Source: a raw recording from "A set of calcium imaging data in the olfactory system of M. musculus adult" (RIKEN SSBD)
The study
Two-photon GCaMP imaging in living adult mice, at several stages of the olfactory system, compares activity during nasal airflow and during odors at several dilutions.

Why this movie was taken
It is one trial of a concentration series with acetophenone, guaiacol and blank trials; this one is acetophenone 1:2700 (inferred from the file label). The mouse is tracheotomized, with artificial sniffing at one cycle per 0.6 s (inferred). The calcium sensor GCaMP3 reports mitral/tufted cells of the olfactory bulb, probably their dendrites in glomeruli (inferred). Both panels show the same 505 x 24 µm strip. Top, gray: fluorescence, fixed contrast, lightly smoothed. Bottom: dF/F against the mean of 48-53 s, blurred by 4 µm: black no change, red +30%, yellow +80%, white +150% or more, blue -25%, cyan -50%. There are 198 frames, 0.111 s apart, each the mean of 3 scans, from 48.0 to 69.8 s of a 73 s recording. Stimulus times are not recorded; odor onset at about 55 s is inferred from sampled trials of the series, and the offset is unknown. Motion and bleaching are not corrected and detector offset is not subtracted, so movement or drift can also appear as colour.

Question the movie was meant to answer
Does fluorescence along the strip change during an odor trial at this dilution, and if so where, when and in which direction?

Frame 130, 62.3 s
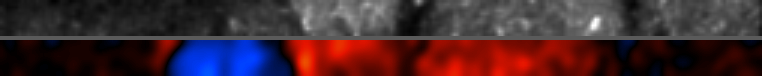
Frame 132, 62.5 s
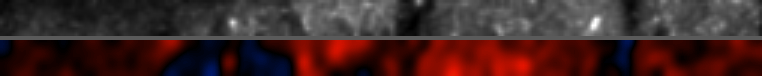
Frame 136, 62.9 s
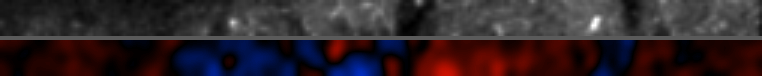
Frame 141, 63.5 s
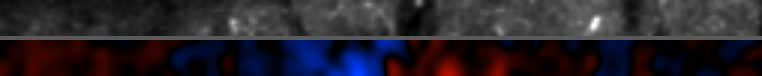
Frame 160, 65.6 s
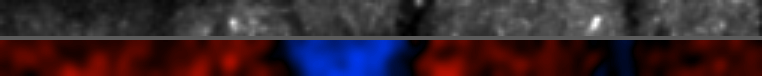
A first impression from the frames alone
Undershoot builds for about 3 s after odor drive ends, then persists with a weak sniff ripple. Frames: the patch is about 2% below its mean at 62.9 s, 10% below at 63.5 s and 15-20% below by 65.3-65.6 s. It is still about 9-17% below in the last half second, with a much reduced ripple. Known: its main GCaMP3 signal fell in roughly half a second, so sensor decay alone does not explain 3 s of deepening. Inference: a slow process may build up, or a slow residual excitation may fade and unmask a depression already present. The undershoot exceeds the pre-odor troughs and approaches the depth of the neighbour's odor suppression, so both patches may be nearing a similar floor when airflow-driven calcium is removed by different routes. The neighbour shows no comparable after-effect of its suppression.

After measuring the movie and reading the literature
Some odor-excited patches dip below rest afterwards
In one mouse, 5 of 13 odor excitations of olfactory-bulb patches were followed by a dip below the resting level with a weaker sniff rhythm, all in two patches, one of which showed no such dip after another odor that suppressed it.

Not tested first: sensory terminals, airflow and odor concentration were not recorded, so nothing here identifies a cause. All data are one mouse, one trial per condition.

The observation holds. After acetophenone 1:2700 the strongly excited patch falls through rest at about 63 s, reaches -18% at 65-66 s in the displayed dF/F and is still near -14% at the end; 11 of 12 sniff cycles lie below -5%, against 0 of 12 in the blank. Its sniff ripple falls to 27-43% while the neighbour's stays normal.

It repeats, with limits. Of 13 region-trials excited above 10%, 5 were followed by a dip, all in two patches; 0 of 7 others and 0 of 5 blank regions dipped. The useful contrast is the neighbour: acetophenone suppresses it and no dip follows (2 of 2 trials), guaiacol excites it and a deep dip with weak ripple follows (2 of 2). So excitation seems needed but is not sufficient. The other 8 excitations ended at or above baseline, some on long tails that could hide a dip.

Does the depression build for 3 s? Probably only in part. The ripple is near its minimum by 63.6 s while the mean keeps falling, and some dendrite-like spots stay bright longer than the rest. The neighbour's dip after guaiacol forms with a 0.3 s time constant and then recovers. That favours fading residual excitation unmasking a depression, although ripple is an indirect gauge.

The 'similar floor' idea has support in one patch. The ripple-mean line from its recovery after guaiacol predicts the ripple during acetophenone suppression within 0.12. But after acetophenone 1:100 region L returns to baseline with ripple at 25-50% and no dip, and the excited patch's remaining ripple is phase-shifted by 36-63 degrees after 1:2700 and about 150 after 1:100. A simple shared gain does not explain these. The neighbour also dips to -14% (top) in the blank's stimulus window with ripple largely kept.

Could processing have made it? dF/F against 48-53 s cannot create a dip confined to one patch with lost ripple. Averaging 3 scans should trim a 0.6 s ripple slightly and equally throughout. The 4 um blur could mix borders but not the patch centre. Offset handling changes depth about twofold, not sign. The excerpt ends at 69.8 s, so recovery and late dips after acetophenone 1:100 are unseen, and a single 24 um strip cannot show whole glomeruli.

The nearest opened paper, PMC4585128, reports habituation of later odor responses by sensory-neuron adaptation; what may be new is the sub-baseline dip with loss of clean-air ripple. The source paper could not be read and may plot it.

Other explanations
R1. Sensory-neuron adaptation (about 35%). For: local to excited patches, lasts seconds, fits published habituation (PMC4585128). Against: terminals not imaged; 8 of 13 excitations without a dip, including R in guaiacol 1:900, the strongest excitation there, though long positive tails could hide one.
R2. Lasting inhibition inside the glomerulus or mitral/tufted after-hyperpolarisation (about 30%). For: local, lowers mean and ripple, could change phase. Against: nothing decisive; untested.
R3. Inhibition from other active patches or odor lingering as a weak inhibitor (about 20%). For: in guaiacol trials L, M and R stay raised while N is low; odors do suppress N. Against: in the main movie M and R are only slightly up and N is normal; acetophenone 1:100 leaves R raised with N only -4%.
R4. Focus, movement, bleaching, display (about 3%). Against: local, shift <1 um, absent from blank E, ripple lost far beyond proportion.
R5. A change in nasal airflow after odor (about 5%). Against: N keeps a normal ripple while E loses it, and the reverse after guaiacol.
R6. A true 3 s build-up as main cause of the deepening in E (about 25%, overlaps with R1-R3). For: mean minimum at 65-66 s. Against: ripple already near minimum at 63.6 s; no build-up in N after guaiacol. Ripple is only an indirect gauge, so not excluded.

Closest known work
Nearest opened: PMC4585128 (Ogg 2015, passages opened). GCaMP2 in M/T and juxtaglomerular cells, 30 s odor; later responses to odor about 70% at 1 min, recovered by 6 min, attributed to sensory-neuron adaptation. Same: local loss of responsiveness after odor. Differs: probes with odor, longer exposure, no post-odor dip or clean-air ripple in the passages read. Left as new, if the source does not show it: the dip below baseline with loss of clean-air sniff ripple in 2 patches.
PMC8059884 (passages opened): M/T suppression usually accompanies glutamate below baseline; mainly during odor.
PMC13116878 (passages opened): basal glomerular activity depends partly on airflow; no short odor after-effect in the passages.
PMC6597857 (passages opened): sparse inhalation-linked suppression.
PMC5960692 (passages opened): post-odor glomerular patterns in fly.
PMC3578271 (passages opened): OFF and inhibited juxtaglomerular cells.
PMC6397952 (passages opened): M/T sensitivity to concentration decreases; adaptation proposed.
PMC11908152, PMC5719977 (opened, no match). PMC7335155, PMC8275716 (passages opened): nothing on this.

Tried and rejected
Drift: registration leaves the dip. Global dimming: other patches not dimmed. Single exponential: poorer fit. 'A dip follows any excitation': rejected, 5 of 13. 'Dip and ripple loss always go together': rejected, L in acetophenone 1:100 loses ripple without a dip. Rebound of N after suppression: none. Absolute brightness between movies: not comparable if contrast differs. Recovery constants (12.6 +/- 3.1 s E; 16.6 +/- 5.0 and 12.5 +/- 1.7 s N): rough, asymptote fixed at baseline and the records end early. Not possible here: terminal imaging, airflow trace, odor concentration trace, repeats in other mice.

